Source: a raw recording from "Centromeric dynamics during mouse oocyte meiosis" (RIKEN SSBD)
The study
A collection of confocal time-lapses of mouse oocytes in meiosis, on SUMO, PIAS ligases, Sgo2 and PP2A at centromeres, and on centromeric cohesion.

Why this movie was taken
It is one of several recordings of a kinetochore-targeted fusion, mEGFP-Rec8f-mCherry-CENP-C, in a cleavable or a non-cleavable (nc) form. This oocyte expresses the nc form, judging by the name. The likely design (inferred, not stated) is that CENP-C holds mCherry at kinetochores, while mEGFP stays there only as long as the Rec8 linker is uncut; the nc form would be the control. Left panel: fluorescence, maximum projection of 5 planes 3.9 µm apart; green is mEGFP, magenta mCherry, probably both on the fusion (the archive's colour key seems to be from another set). Overlap looks white. Right panel: transmitted light, middle plane only. Field 35 µm, 0.138 µm per pixel; 270 frames, about 2.01 min apart, 0 to 539.9 min. The starting stage is not recorded; no treatment is stated. Whole-field jumps are probably microscope re-centring. Images are smoothed, with fixed contrast; bleaching is uncorrected. The wide plane spacing can miss spots.

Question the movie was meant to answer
How do the green and magenta signals of the non-cleavable fusion, and their relative levels, behave over time in meiosis?

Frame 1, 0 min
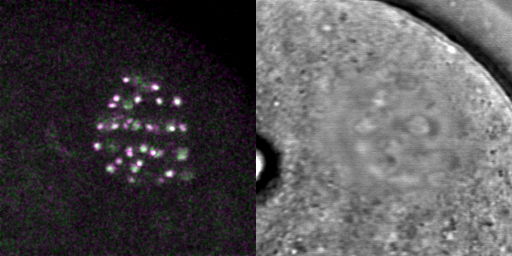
This is a mouse oocyte in meiosis I, a very large cell carrying 20 bivalents, each a pair of homologous chromosomes joined by crossovers and by Rec8-containing cohesin. The two sister kinetochores of each homologue normally act as one unit, so a bivalent is pulled toward opposite poles. At anaphase I, separase cuts Rec8 along the arms and homologues part, while Sgo2 and PP2A keep pericentromeric Rec8 dephosphorylated and resistant until meiosis II. Rec8 at the kinetochore itself is less protected: in other mouse oocytes it is cut around anaphase I, which lets sister kinetochores individualize (PMC8629431). The fusion brings a Rec8 fragment to the kinetochore through CENP-C. If the linker is cut, mEGFP should leave while mCherry stays; the non-cleavable form should keep both, so it controls for bleaching and turnover.

The oocyte has probably already broken down its germinal vesicle and is in prometaphase I or later, before anaphase. A granule-poor zone near the cortex shows no clear nuclear boundary, and chromosome-like bodies lie within it. Roughly 35 to 40 kinetochore foci, close to the 40 expected, spread over about 12 by 14 µm in a single group, with no separated sets. Most foci carry both mEGFP and mCherry, as an intact fusion would. A few dimmer, blurred ones look richer in mEGFP, perhaps because they lie out of focus. The spindle axis cannot yet be assigned.

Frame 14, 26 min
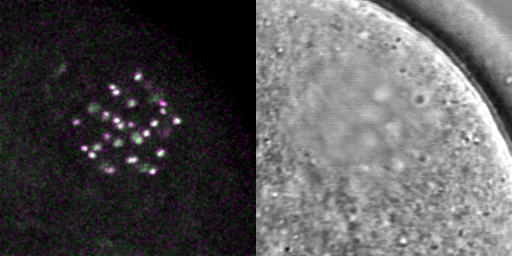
The bivalents are still being reshuffled, with no sign of homologue separation, which fits prometaphase I. The kinetochores change their relative positions from one time point to the next. The loose rows seen at the start tilt and are mostly gone by 26 min, yet the foci remain one group about 13 to 14 µm across, with neither a metaphase plate nor two opposed sets. Probably a young spindle is turning the bivalents while kinetochore-microtubule attachments form and break; in mouse oocytes, stable biorientation is known to take hours. The group keeps to its granule-poor zone, with no clear move toward the cortex.

About 30 foci can now be counted, but kinetochores lying between the widely spaced planes could explain the drop. Both mEGFP and mCherry persist on most, as expected of an uncut linker, although before anaphase a cleavable one should look the same. The mEGFP-rich look of blurred foci fluctuates without trend, which favours focus over any real change in ratio.

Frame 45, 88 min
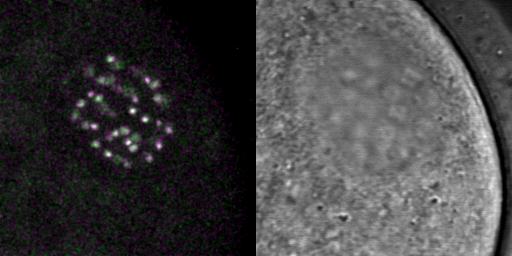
The oocyte is still before anaphase I, most likely in prometaphase I, with bivalents being moved by microtubules that have not yet settled them into a stable arrangement. The kinetochores line up in slanting rows at about 68 min, loosen by 78 min, and form a looser pattern by 88 min. One pair of foci strays about 2 to 4 µm outside the group at 68 min and is back at its edge by 78 min, possibly a bivalent whose attachment was being corrected. The group remains about 13 by 15 µm, with no sustained approach to the cortex, and ring-like bodies in the granule-poor zone are probably bivalents with homologues still joined. I earlier ruled out a metaphase plate too firmly: one seen obliquely or end-on could look round.

Roughly 35 foci are again visible, so the earlier drop was probably sampling. Both fluorophores look somewhat dimmer, probably from focus or bleaching, but mEGFP is not selectively lost, consistent with an intact linker.

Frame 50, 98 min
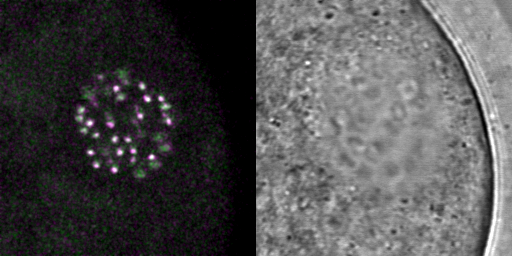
The oocyte still looks to be in prometaphase I, with microtubules rearranging the bivalents but no homologue separation. The kinetochores form loose clusters at 90-92 min and slanting, often paired foci at 94 min, then a roundish array about 13 by 14 µm by 98 min, with foci around its rim and across its interior. Bivalents lying on the surface of a ball-like early spindle could give this pattern, as is known soon after germinal vesicle breakdown; a plate tilted or seen nearly end-on remains possible, and a projection cannot separate them. The ring-like bodies persist, so chiasmata and arm cohesion probably still hold homologues together. The group stays about 8-10 µm from the cortex, with no convincing migration.

Many foci look bright in both mEGFP and mCherry again by 96-98 min, so focus, rather than bleaching, probably explains most of the earlier dimming. The fusion therefore appears intact, while the mEGFP-rich foci are again mainly the blurred ones.

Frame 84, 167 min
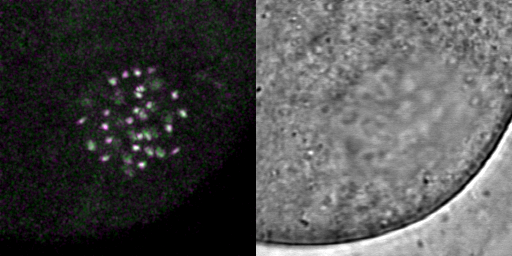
The oocyte remains in prometaphase I, but its spindle may be starting to elongate. The kinetochores form near-parallel rows at about 110 min and again from 132 to 142 min, then mix into a less regular group by 151-167 min. Microtubules therefore still seem to be moving the bivalents without fixing them on a plate. By 155-167 min the granule-poor zone looks drawn out obliquely, past the kinetochores on one side. From about 151 min a faint, curved thread of fusion signal lies several micrometres beyond the group on that same side. It is too thin and diffuse to be a set of kinetochores; material gathered at a spindle pole could look like this, since acentriolar microtubule-organizing centres in mouse oocytes can stretch into ribbons before merging at the poles (PMC4501430). That would suit a ball-like spindle becoming bipolar, though no spindle marker confirms the axis or the pole.

The kinetochore group stays about 14-15 µm across, without two opposed sets, so homologues are probably still joined. Its edge lies roughly 7-9 µm from the cortex, no convincing approach. Most foci still carry both mEGFP and mCherry, with no selective mEGFP loss, as expected of an intact linker before separase activation.

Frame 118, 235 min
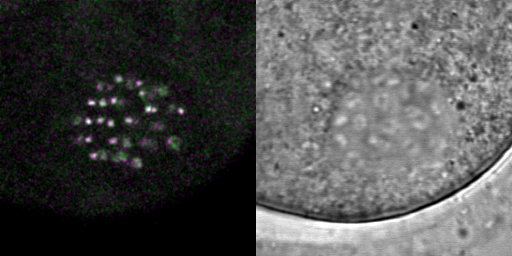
The oocyte is still before anaphase I, with microtubules rearranging joined bivalents. Its kinetochores scatter at 179 min, form rows by 201 min, mix again at 213 min and line up at 223 and 235 min, so no arrangement has settled. About 35 foci remain in one group, roughly 12 by 15 µm. The faint curved thread still lies 4-5 µm beyond the group from 171 to 211 min, reaches its edge by about 219 min and can no longer be told apart at 223 min. It stays thin and diffuse while nearby kinetochores are sharp, so material at a spindle pole is a likelier source than a stray bivalent, though a bivalent lying between the imaged planes is not excluded.

The granule-poor zone, drawn out at 179-189 min, is rounder by 223-235 min, when ring-like bodies, probably bivalents, stand apart across it. This weakens my reading of steady spindle elongation. A spindle tipping toward the viewing axis would also fit, and would bring a pole over the kinetochores, though without a spindle marker this is a guess. The group stays about 7-8 µm from the cortex.

Both mEGFP and mCherry persist on most foci, with slight dimming shared by the two, so the linker shows no sign of cutting.

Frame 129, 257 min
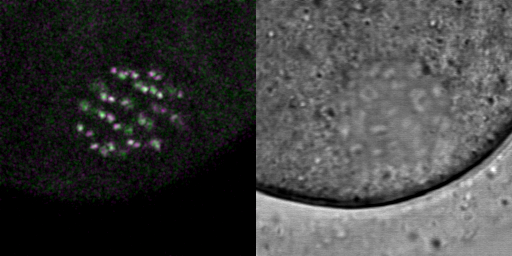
The oocyte remains before anaphase I, but its bivalents may be sharing a common orientation for longer than in most earlier rearrangements. The rows present at 235 min break into a rounder arrangement by 239 min. Slanting rows then emerge from about 241 min and are clear at 249 and 253-257 min, with many kinetochores in short pairs or strings along the slant. Microtubules pulling joined homologues along a shared spindle axis could produce this; rotation of the whole spindle could also have tilted the rows. Earlier rows dissolved, so this order need not last, but their loss could reflect a tilting spindle as well as released attachments, and says little about biorientation.

About 35-40 foci remain in one group, roughly 12 by 15 µm, and ring-like bodies persist, so homologues are probably still joined. The group stays about 6-7 µm from the cortex, without clear migration.

Both mEGFP and mCherry persist. More neighbouring foci look skewed toward one or the other at 257 min, but in both directions, which suggests movement between channel exposures or noise rather than linker cutting.

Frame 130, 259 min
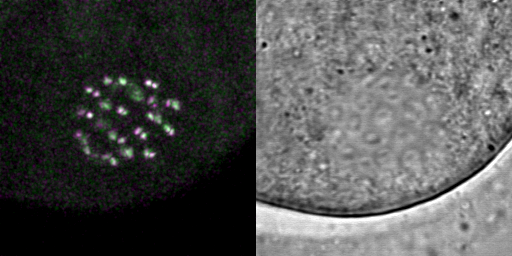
The bivalents keep the shared slant they had two minutes earlier. The kinetochores form a rounded outline with others inside, but neighbouring foci still pair along nearly the same direction, about 1 µm apart, and the group keeps its size of about 12 by 14 µm. The oocyte is therefore still before anaphase I, with homologues probably joined and part of their common orientation intact. The small differences from 257 min could come from a slight turn of the spindle or from sampling, because the cytoplasmic granules and cortex also change appearance, which suggests a shift in focus.

The group stays roughly 7 µm from the cortex. Rounded, ring-like bodies remain in the granule-poor zone, probably bivalents with homologues still joined.

Both mEGFP and mCherry persist on most foci, and the mEGFP-rich ones are again mainly diffuse, so the linker shows no sign of cutting.

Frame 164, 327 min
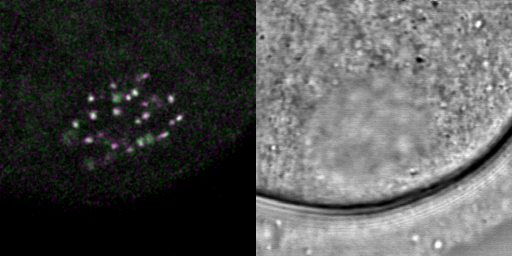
The oocyte still holds its bivalents in one group before anaphase I, but the spindle probably turns until it is seen nearly end-on and then tips away again. The slanting pairs shorten into single or double spots at 265 min, return at 271 min and are gone by about 281 min. From about 289 to 311 min only some 20-25 large, bright foci are resolved, evenly spaced about 2 µm apart, many forming a rounded outline around a sparser interior. That is close to the number of bivalents rather than the number of kinetochores, as expected if the two homologous kinetochores of each bivalent lie one behind the other along the line of sight. By 315 min the foci split again, with a row lining the cortex-facing side; 35 to 40 are visible by 321 min, and by 327 min the group is drawn out obliquely, about 15 by 9-10 µm. In other mouse oocytes, prometaphase bivalents gather in a belt around the spindle equator (PMC12457643), and rotation of such a belt or plate would explain the whole sequence. A second cause, kinetochores missed between planes, is possible, and no spindle marker decides.

At 327 min the foci are somewhat dimmer and the ring-like bodies blurred, so focus has probably shifted; this also makes the slightly smaller gap to the cortex, about 5-6 µm, uncertain.

Most foci keep both mEGFP and mCherry. A few favour mCherry, but others favour mEGFP, so nothing indicates linker cutting.

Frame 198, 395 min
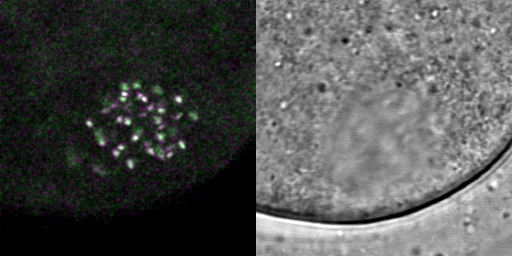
The oocyte is still before anaphase I, and its kinetochores have returned to a rounded array that persists better than most earlier arrangements. The drawn-out group at 327 min broadens by 339 min and is roundish from 349 to 395 min, about 11-13 µm across, with foci around the rim and inside. Some 35-40 foci are resolved, so homologous kinetochores are no longer hidden behind one another and the spindle is probably not seen end-on. A ball-like prometaphase spindle would look like this, but so would a plate of stretched bivalents seen obliquely or from the side, because stretching holds each pair of homologous kinetochores well apart along the spindle. Neighbouring kinetochores still change places, and a sparse band across the group at 383 min has filled by 395 min, so it was not homologue separation. One or two faint, diffuse patches appear beyond one edge from about 361 min and are clearer at 391-395 min. They could be material at a spindle pole or a bivalent out of focus.

The group remains about 6-7 µm from the cortex, so the closer position at 327 min was not a lasting approach. The cortical ripple at 383 min accompanies scan-line displacement and is not evidence of contraction.

Most foci carry both mEGFP and mCherry and are at least as bright as before 327 min, so the dimming there was probably focus and the linker still appears intact.

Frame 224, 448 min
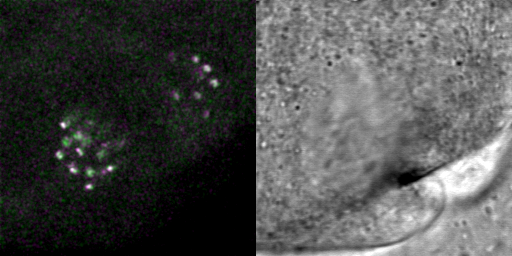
The oocyte has entered anaphase I and homologues have parted. Its kinetochores still form one group about 10 by 13 µm at 440-442 min, but by 444 min there are two sets, with centres about 11 µm apart. They are about 14 µm apart at 446 min and 18 µm at 448 min, nearly parallel to the cortex, so they separate at roughly 1.8 µm per minute. Endogenous separase has probably cut arm cohesin, letting microtubules pull the sets poleward.

The cortex flattens from 440 to 444 min, then by 446 min folds inward beside the gap between the sets, with a large lobe bulging next to it. Furrow ingression by actomyosin near the spindle midzone would explain this, although polar body completion is not visible.

From about 395 to 440 min the diffuse patches lay up to 12 µm from the centre of the group, roughly along the later separation axis. A spindle pole is a likely place for them, with a bivalent near a pole as the less likely alternative. About 13 and 9 foci are clearly resolved at 448 min, but plane sampling prevents judging segregation.

The ratio of mEGFP to mCherry on the brighter foci shows no step and varies by about 15% either way, as before separation. In two oocytes of this dataset with the cleavable fusion, kinetochore mEGFP falls to about half relative to mCherry within some 2-6 min of separation. This is the first informative support here for an uncut linker. The departing set leans slightly to mEGFP at 446 min and to mCherry at 448 min, so its skew is not consistent.

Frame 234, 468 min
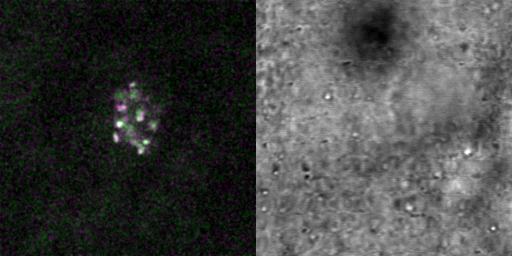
The oocyte moves on from homologue separation toward late anaphase I or telophase I, with the retained chromosome set drawing together. It narrows from about 9 by 9 µm to about 5-6 by 9 µm, mostly by 462 min, and then stays compact. Poleward microtubule pull is a likely cause, although a set turning edge-on would also look narrower. The other set shows only a few dim foci about 24 µm away at 452 min, is diffuse at 454 min and is absent from 458 min. It probably left the sampled depth or field as the microscope followed its sister set, rather than being lost.

A boundary extends from the cortical fold along the granule-poor zone between the sets at 452-454 min, consistent with a deepening cytokinetic furrow. The lobe beside the fold gives way to a small rounded body, about 7 µm across, at its mouth. The cortex then leaves view, so polar body completion remains undecided, as does which set the oocyte keeps.

Some 15-20 foci retain both mEGFP and mCherry in unchanged proportion 24 min after separation. In oocytes of this dataset with the cleavable fusion, mEGFP is still strongly depleted at this interval, so this is the strongest evidence here for an uncut linker. The departing set faded in both, and its last dim foci, which lean to mCherry, are too few to judge.

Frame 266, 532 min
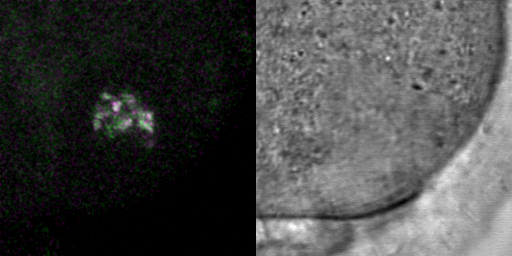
The oocyte has probably passed from telophase I into assembling a meiosis II spindle around the chromosomes it kept. The compact set loosens to about 9 by 10 µm at 478 min, narrows to a slanting band about 8 by 5-6 µm by 500-522 min, and curves into an arc by 532 min. New microtubule attachments could be gathering the dyads, each a pair of joined sisters, toward a plate. A tilting spindle could also produce this, and there is no stable metaphase II plate.

The returning cortex encloses broad, granular cytoplasm around this set at 532 min, with a curvature that fits a cell more than 50 µm across at this level. That is far larger than a usual polar body, so the set is probably in the oocyte, although an unusually equal division is not excluded. It lies about 6-8 µm from the cortex beside a granule-poor zone. No polar body can be identified with confidence.

Most foci keep both mEGFP and mCherry about 88 min after homologues parted, and brightness rises and falls without selective mEGFP loss. This late persistence adds little on its own: in two oocytes of this dataset with the cleavable fusion, mEGFP largely returned to kinetochores within about 60-90 min. Separase is inhibited again on entry to meiosis II (PMC12436617), so newly made fusion would probably stay whole in either form.

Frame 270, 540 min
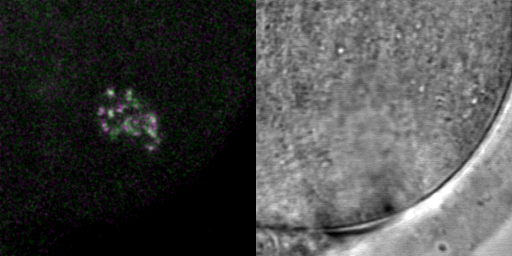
The oocyte is probably still in prometaphase II, with microtubules moving the retained dyads before they settle on a plate. The arc of kinetochores opens from about 534 min, and by 540 min a looser slanting group covers about 9 by 9 µm, with distinct foci at one end and a denser cluster at the other. Shifting attachments could cause this, as could a rotating spindle. About 20 foci are resolvable; some lie close together, but sister kinetochore pairs cannot be identified reliably. The set stays together, with no sign of anaphase II, about 6-7 µm from the cortex. The cortex looks smoother and rounder, but granules change too, so focus shift is as likely as relaxation. No polar body is identifiable.

mEGFP and mCherry both remain about 96 min after homologues parted, dim and in nearly equal proportion, with small skews in both directions. This fits an uncut linker but does not prove it, because in oocytes of this dataset with the cleavable fusion, mEGFP too has largely returned by this interval. The merged display gives a relative ratio only, not absolute amounts.

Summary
In meiosis I, microtubules orient bivalents while chiasmata and Rec8 cohesin hold homologues together; separase then releases arm cohesion. From 0 to 442 min this oocyte kept its kinetochores in one group, usually about 12-15 µm across, consistent with prolonged prometaphase I and perhaps a late metaphase. Rows and rounded arrays repeatedly formed and dissolved, through changing attachments, spindle rotation or both. Rotation is best supported at 289-311 min, when only 20-25 evenly spaced foci were resolved, close to the number of bivalents, as if the spindle were seen end-on; 35-40 were visible again by 321 min. At 349-395 min some 35-40 foci formed a steadier round array, so an end-on plate is unlikely then.

By 444 min homologues had parted into two sets about 11 µm apart, reaching 18 µm at 448 min, while the cortex folded inward near the gap, probably cytokinetic furrowing. The retained set tightened by 462 min as its partner left view. It narrowed into a band at 500-522 min, an arc at 532 min and a looser group at 540 min, consistent with prometaphase II. No anaphase II occurred. It lies in a cell more than 50 µm across, probably the oocyte. Granular material outside the cortex might be a polar body, but its chromosomes are not visible.

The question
Largely answered for this oocyte. mEGFP and mCherry persist together on most foci before anaphase, at separation (444-448 min) and to 540 min. Both dim by roughly a fifth over the first two hours, then hold near a plateau until anaphase, and are dimmer late, through bleaching, turnover or depth. Their ratio drifts slightly toward mEGFP over hours, by about a tenth, but shows no step at separation or in the next 24 min. In two oocytes of this dataset with the cleavable fusion, mEGFP fell to half or less of its earlier ratio to mCherry within minutes of separation and mostly returned over the next 60-90 min; a second non-cleavable oocyte showed no such fall. The frames from 444 to about 470 min are therefore the real test, and they support an uncut linker. Later persistence does not discriminate. A few dim mCherry-leaning foci in the departing set could not be followed. Meiosis II cleavage is untested.

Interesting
1. Homologues separated nearly parallel to the cortex, with a deep fold and a large lobe between the sets (446-454 min). Furrowing deep in the oocyte, before the spindle has moved outward, gives large polar bodies in other mouse oocytes (PMC7341875), and one oocyte of this dataset with the cleavable fusion formed a body about 30 µm wide. The geometry is moderately certain in projection; the outcome here is unknown. Whole-oocyte 3D imaging with tubulin and membrane markers would test it, with uninjected controls for any effect of injection or fusion.

2. Faint fusion signal lay outside the kinetochore group: a curved thread early (10-75 and 151-219 min), then diffuse patches up to 12 µm from the group centre through 440 min, along the later separation axis. It probably marks spindle-pole material; an oocyte with the cleavable fusion shows a similar streak on its separation axis before anaphase. A bivalent near a pole, risking aneuploidy, remains possible for the late patches. Confidence is low to moderate. A pole marker such as Cep192, dense z-sampling and chromosome counts in the egg would decide.

3. Kinetochore rows, pairs and single spots alternated for hours, and the count of resolved foci halved and recovered within about half an hour. Whole-spindle rotation explains this better than repeated reattachment. Confidence is moderate, because planes are widely spaced. Labelled spindle poles and 3D tracking could separate collective rotation from individual bivalent movements.

